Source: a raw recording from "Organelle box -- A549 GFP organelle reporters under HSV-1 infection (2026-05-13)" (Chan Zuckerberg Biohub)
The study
Live A549 human lung adenocarcinoma cells, each well carrying one GFP-tagged organelle marker, are filmed uninfected or with mCherry-tagged herpes simplex virus 1 (HSV-1) at MOI 3. The collection covers eight markers; for this one there are 15 infected fields (well B4) and 9 uninfected control fields (well A4).

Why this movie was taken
It is one infected field from well B4, not chosen for what it shows. Four panels of the same field: top left, GFP-VPS35 (retromer / endosomes), a maximum projection that may not span the whole cell depth; top right, label-free phase reconstructed from brightfield, one plane; bottom left, the virus's mCherry, which fills infected cells, one plane; bottom right, Hoechst (DNA), one plane. Spinning-disk confocal, 0.352 µm per pixel. Only 8 frames, at 0, 3, 6, 9, 12, 15, 18 and 21 h after virus was added, so cells can move, divide or detach unseen between frames. Contrast is fixed, with gamma 0.7 for fluorescence; the brightest parts can saturate. Bleaching, drift and focus are not corrected. Fields of one well may overlap and are not independent replicates.

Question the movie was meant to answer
After HSV-1 is added, do the VPS35 signal, cell shape, viral mCherry and nuclear DNA stain change over 21 h, and if so when and in which cells?

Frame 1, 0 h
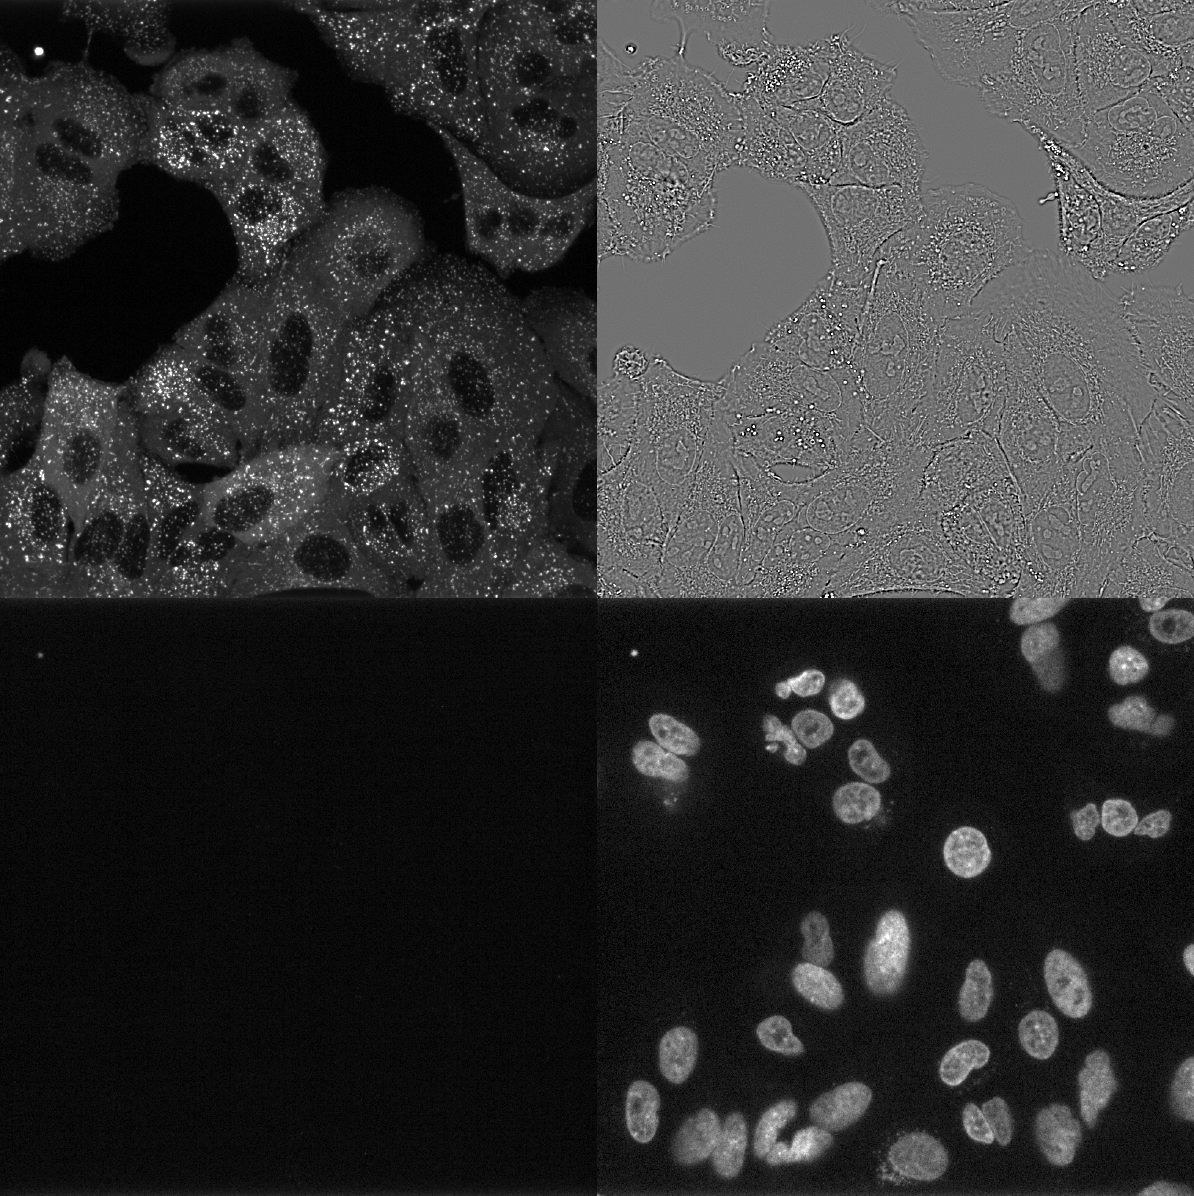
These are A549 lung adenocarcinoma cells growing as joined epithelial islands, with HSV-1 just added. VPS35 is the core of retromer, which cycles between cytosol and endosomes, where it sorts receptors and other membrane proteins back to the trans-Golgi network or plasma membrane and so spares them from lysosomal degradation. GFP-VPS35 shows both pools here: bright puncta, presumably retromer-coated endosomes, over a dim cytosolic haze that leaves the nuclei dark. Puncta are dispersed in some cells and crowded near the nucleus in others, so cells differ before infection could have had much effect.

In other work, HSV-1 capsids travel along microtubules to nuclear pores and release DNA into the nucleus; viral replication then pushes host chromatin aside, and new particles acquire envelopes from trans-Golgi or endosomal membranes. The experiment asks whether retromer endosomes, cell shape and chromatin change along the way.

No cell yet shows viral mCherry, as expected, since the reporter must first be expressed; its absence cannot tell us which cells virus has entered. The cells are flat, spread and mostly in contact around open gaps. Hoechst shows mostly oval nuclei with textured chromatin and dark nucleolar areas, though several are already lobed or irregular, a starting feature not to be credited to the virus later.

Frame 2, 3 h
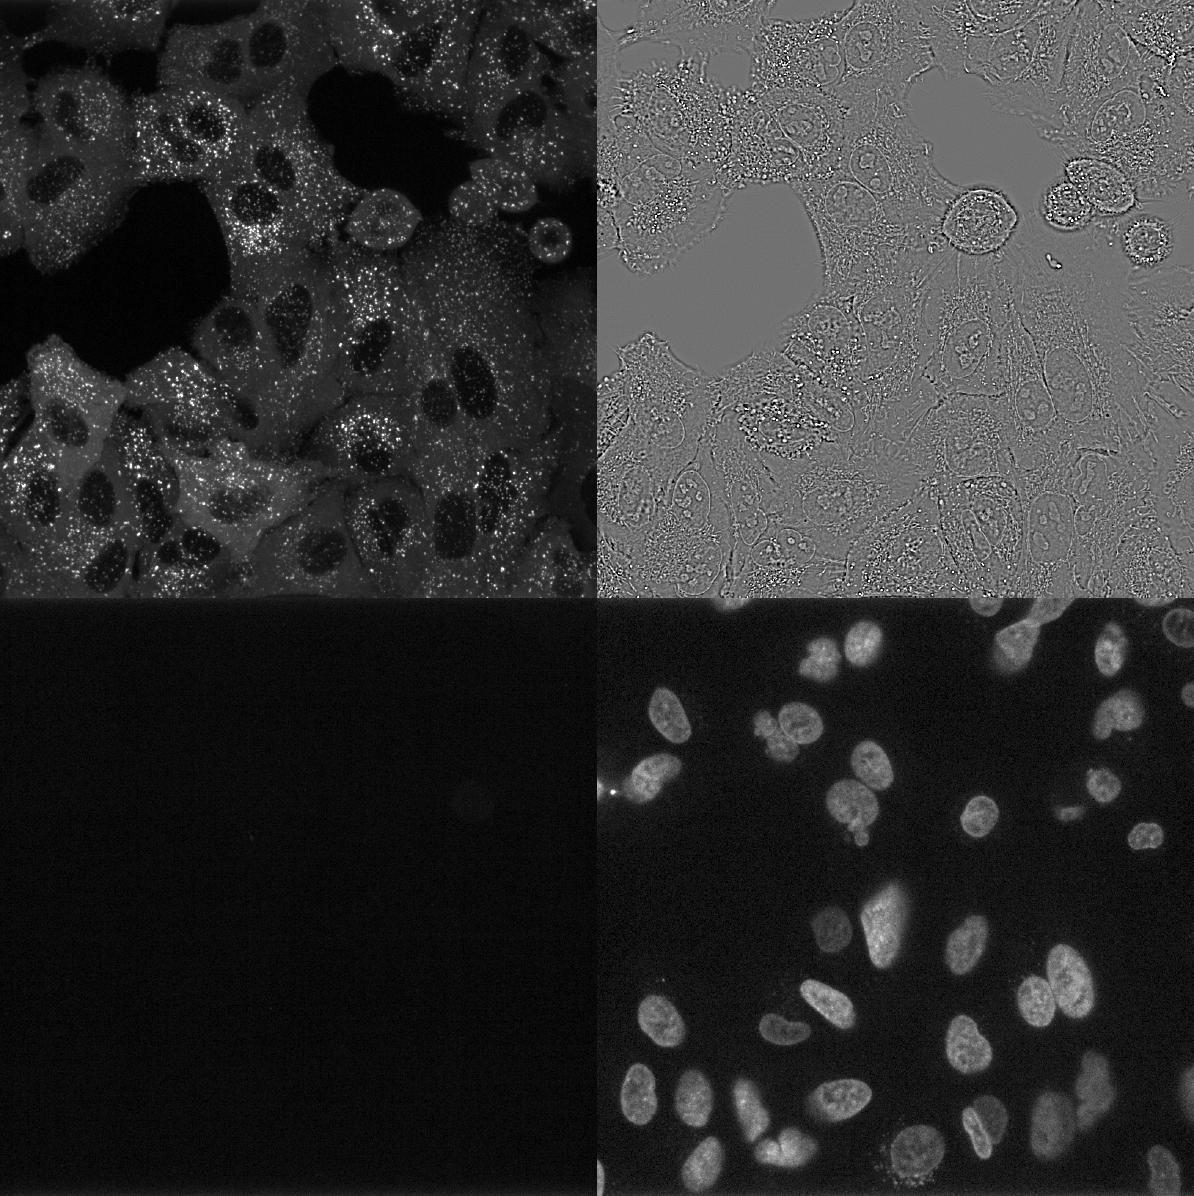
Over the first 3 h most cells keep crawling and spreading as uninfected epithelium would, with islands reshaping around the gaps, but four cells beside the upper gap have pulled in and rounded. Three probably come from the small cluster already bordering that gap, and the fourth from the spread cell facing it. Their Hoechst-stained nuclei are small but still outlined, without condensed chromosomes, so this looks like loss of spreading and adhesion rather than mitosis. In other work HSV-1 remodels the cytoskeleton and rounds cells, but stress or ordinary detachment at a free edge could do the same.

One of the rounded cells coincides with a barely detectable mCherry haze, perhaps the first viral expression, though autofluorescence is possible this close to background. Elsewhere mCherry is absent, which does not exclude entry.

Spread cells retain dispersed or perinuclear VPS35 puncta, so retromer endosomes show no general change yet. Their nuclei remain mostly textured, without clear chromatin displacement.

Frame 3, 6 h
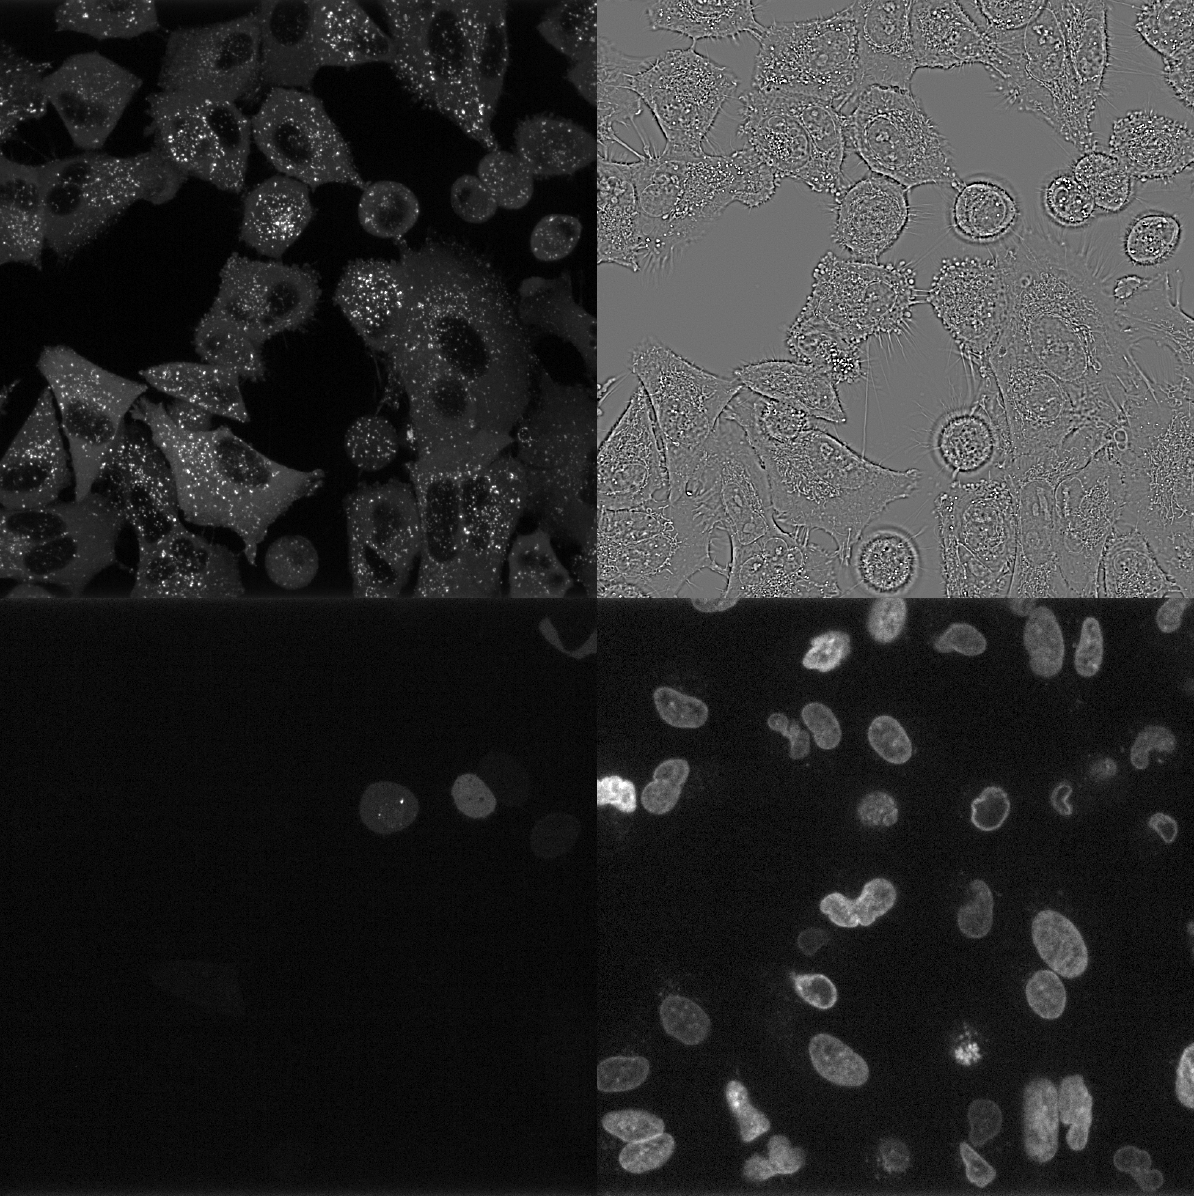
Viral gene expression is now clear in all four cells that rounded by 3 h: mCherry is distinct in two and faint in the others. This supports the 3 h haze as early expression and favours infection over ordinary detachment for that rounding. In at least three of them, Hoechst has moved to a thin rim around a dark interior, as expected if viral replication compartments are pushing host chromatin to the nuclear edge. A tapered, still-attached cell shows a similar rim with barely detectable mCherry, so chromatin displacement need not await full rounding.

Across the field, islands pull apart and cells contract, leaving retraction fibres; the area they cover falls from about 86% to 72%. Many lack detectable mCherry, but two uninfected fields kept spreading over the same 3 h, so infection below detection explains this better than general culture stress.

VPS35 looks more diffuse with fewer puncta in the strongest mCherry cells, but puncta persist elsewhere; rounding itself alters the projection. Two further cells have rounded. The low one has barely detectable mCherry, like the tapered cell; the other has none and contains clumped DNA, either mitotic or dying.

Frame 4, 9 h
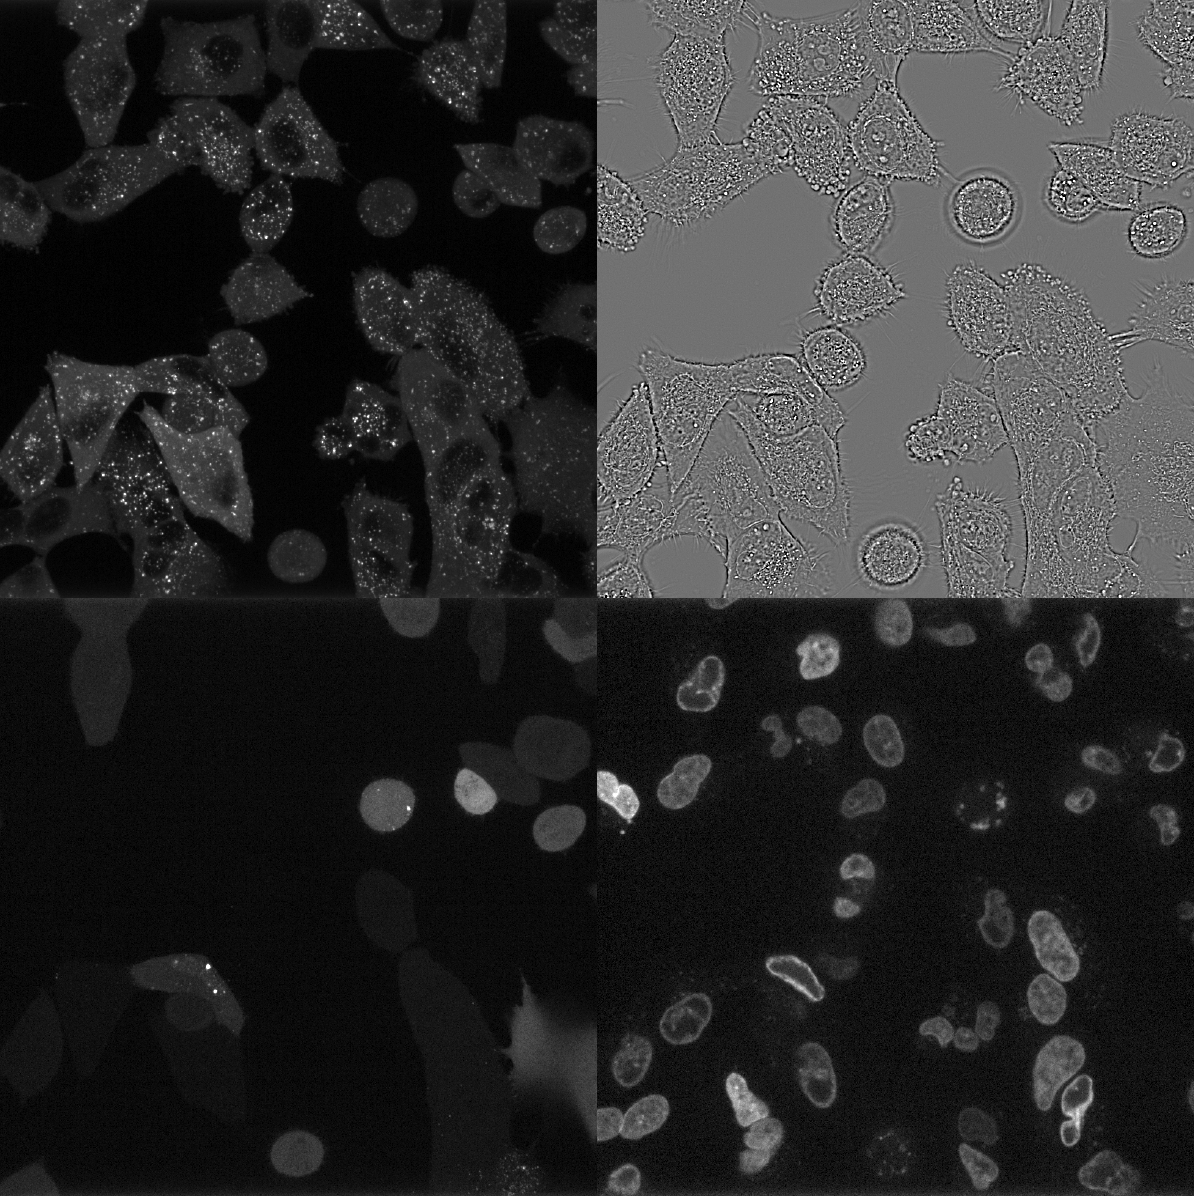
HSV-1 expression is spreading through the field, and the chromatin changes spread with it. mCherry has risen in all four early rounded cells, and it is now clear in the tapered rim-nucleus cell and in the low rounded cell that was barely detectable at 6 h. It also appears, mostly weakly, in many attached cells, so the positive share of the field rises from about 2% to 23%. This staggered onset fits differences in viral dose or in the pace of infection.

Several nuclei that were textured at 6 h now have Hoechst rims or strands around dark interiors, including in an elongated upper cell with new mCherry, probably as replication compartments expand. In one strongly positive round cell the rim has broken into scattered clumps, suggesting more advanced chromatin disruption or death.

VPS35 is mostly diffuse in the strongest round cells, but puncta persist in many faintly positive ones, so endosomal change appears to lag expression.

One early rounded, weakly positive cell has flattened again, so rounding is not always irreversible. Where the mCherry-negative cell had clumped DNA, spread, blebbing material with several small nuclei now lies, favouring mitosis, perhaps abnormal, over death.

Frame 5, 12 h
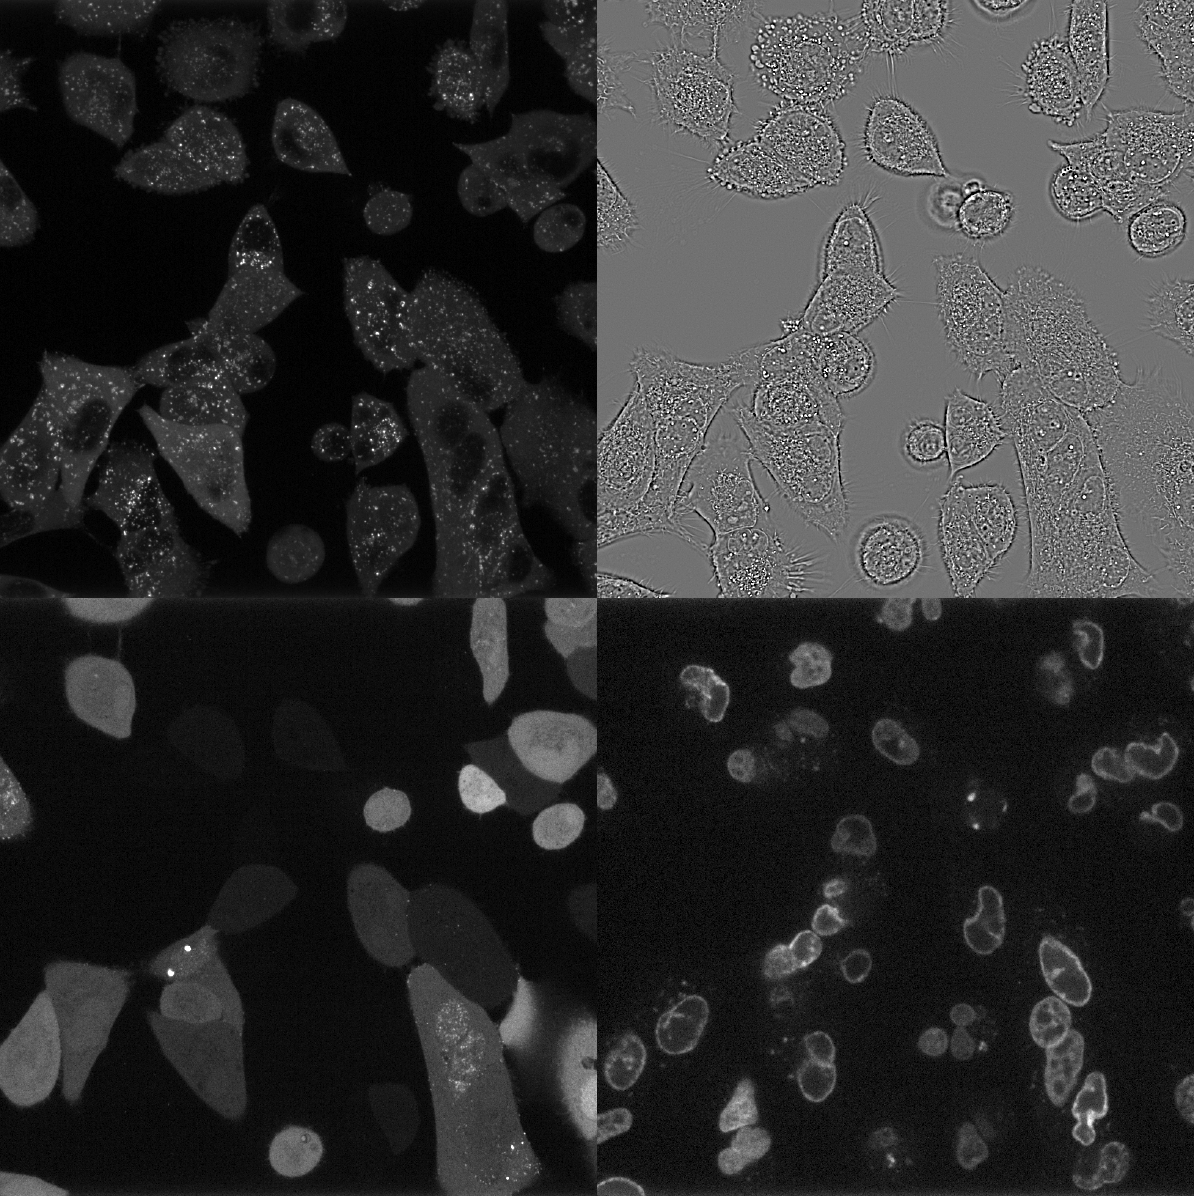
Between 9 and 12 h, attached cells move strongly into viral expression. mCherry rises sharply in the tapered upper-left cell, the lower-left group and a large cell beside the early rounded pair, so late starters are catching up. In the long spread cell, fine mCherry speckles now overlie its nuclei, possibly viral assemblies, though the reporter's fusion is not stated.

Host chromatin is displaced more widely. Rims around dark interiors replace textured nuclei even in weakly positive cells, consistent with expanding replication compartments.

The newly bright cell beside the rounded pair has sparse VPS35 puncta, but it had lost most of them by 9 h, before its mCherry rose steeply; the equally committed upper-left and lower-left cells keep theirs. Retromer dispersal therefore varies between cells rather than following mCherry directly.

The round cell with clumped DNA has shrunk beside blebs, leaving a few compact Hoechst spots in this plane, yet its mCherry still rises, so it may be dying or only contracted. The blebbing, multinucleate material has resolved into a small round body and an attached cell with small nuclei, supporting uneven division. The mCherry-negative upper cell with textured chromatin has contracted, so shape change need not follow detectable expression.

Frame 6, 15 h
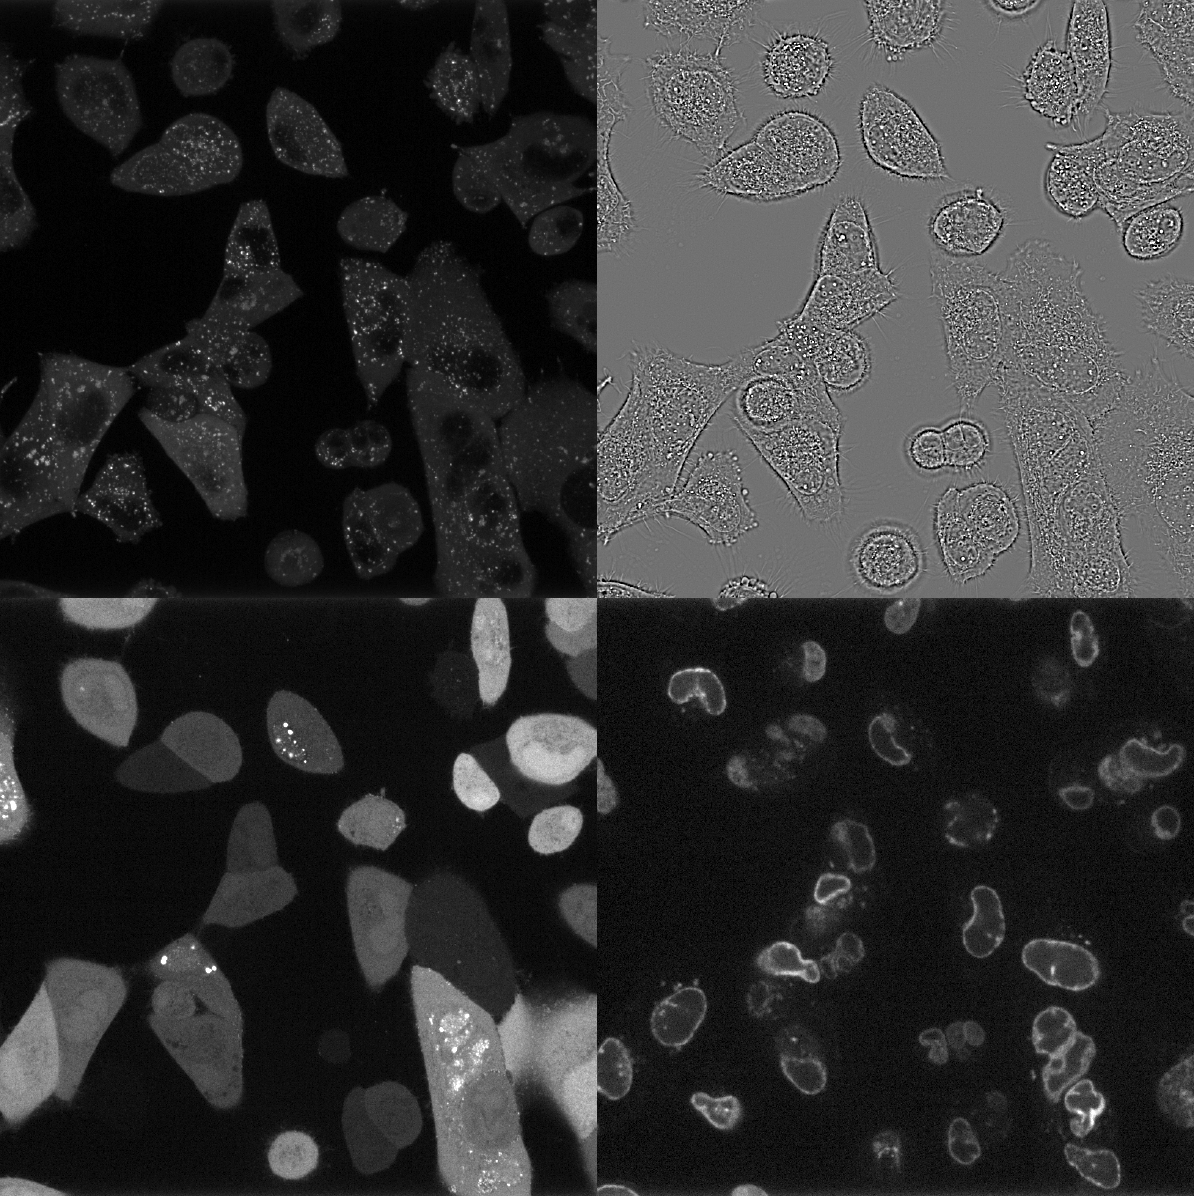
Late-starting cells now move deeper into infection, and viral mCherry gathers over nuclei. The teardrop cell, barely positive at 12 h, has gained bright mCherry foci over a nucleus whose Hoechst stain has retreated to an uneven rim. In the long spread cell, the fine nuclear speckles have grown into larger clumps. Such foci could be replication or assembly sites, or protein aggregates; many equally positive cells lack them.

mCherry has also appeared or risen in the upper pair, the central pair and the low pair. Chromatin can still change first: the contracted lower-left cell now has a Hoechst rim without clear mCherry. The mCherry-negative upper cell has fully rounded, its footprint shrinking from about 1,070 to 390 µm².

VPS35 puncta persist in the teardrop and long cells, so retromer endosomes survive substantial nuclear change.

The early rounded cell with clumped DNA has enlarged again, from about 260 to 390 µm², with its Hoechst clumps arranged around the nuclear edge and its mCherry and VPS35 puncta little changed. It is therefore more likely a living, late-stage infected cell than a dying one, if, as seems probable, it is the same cell.

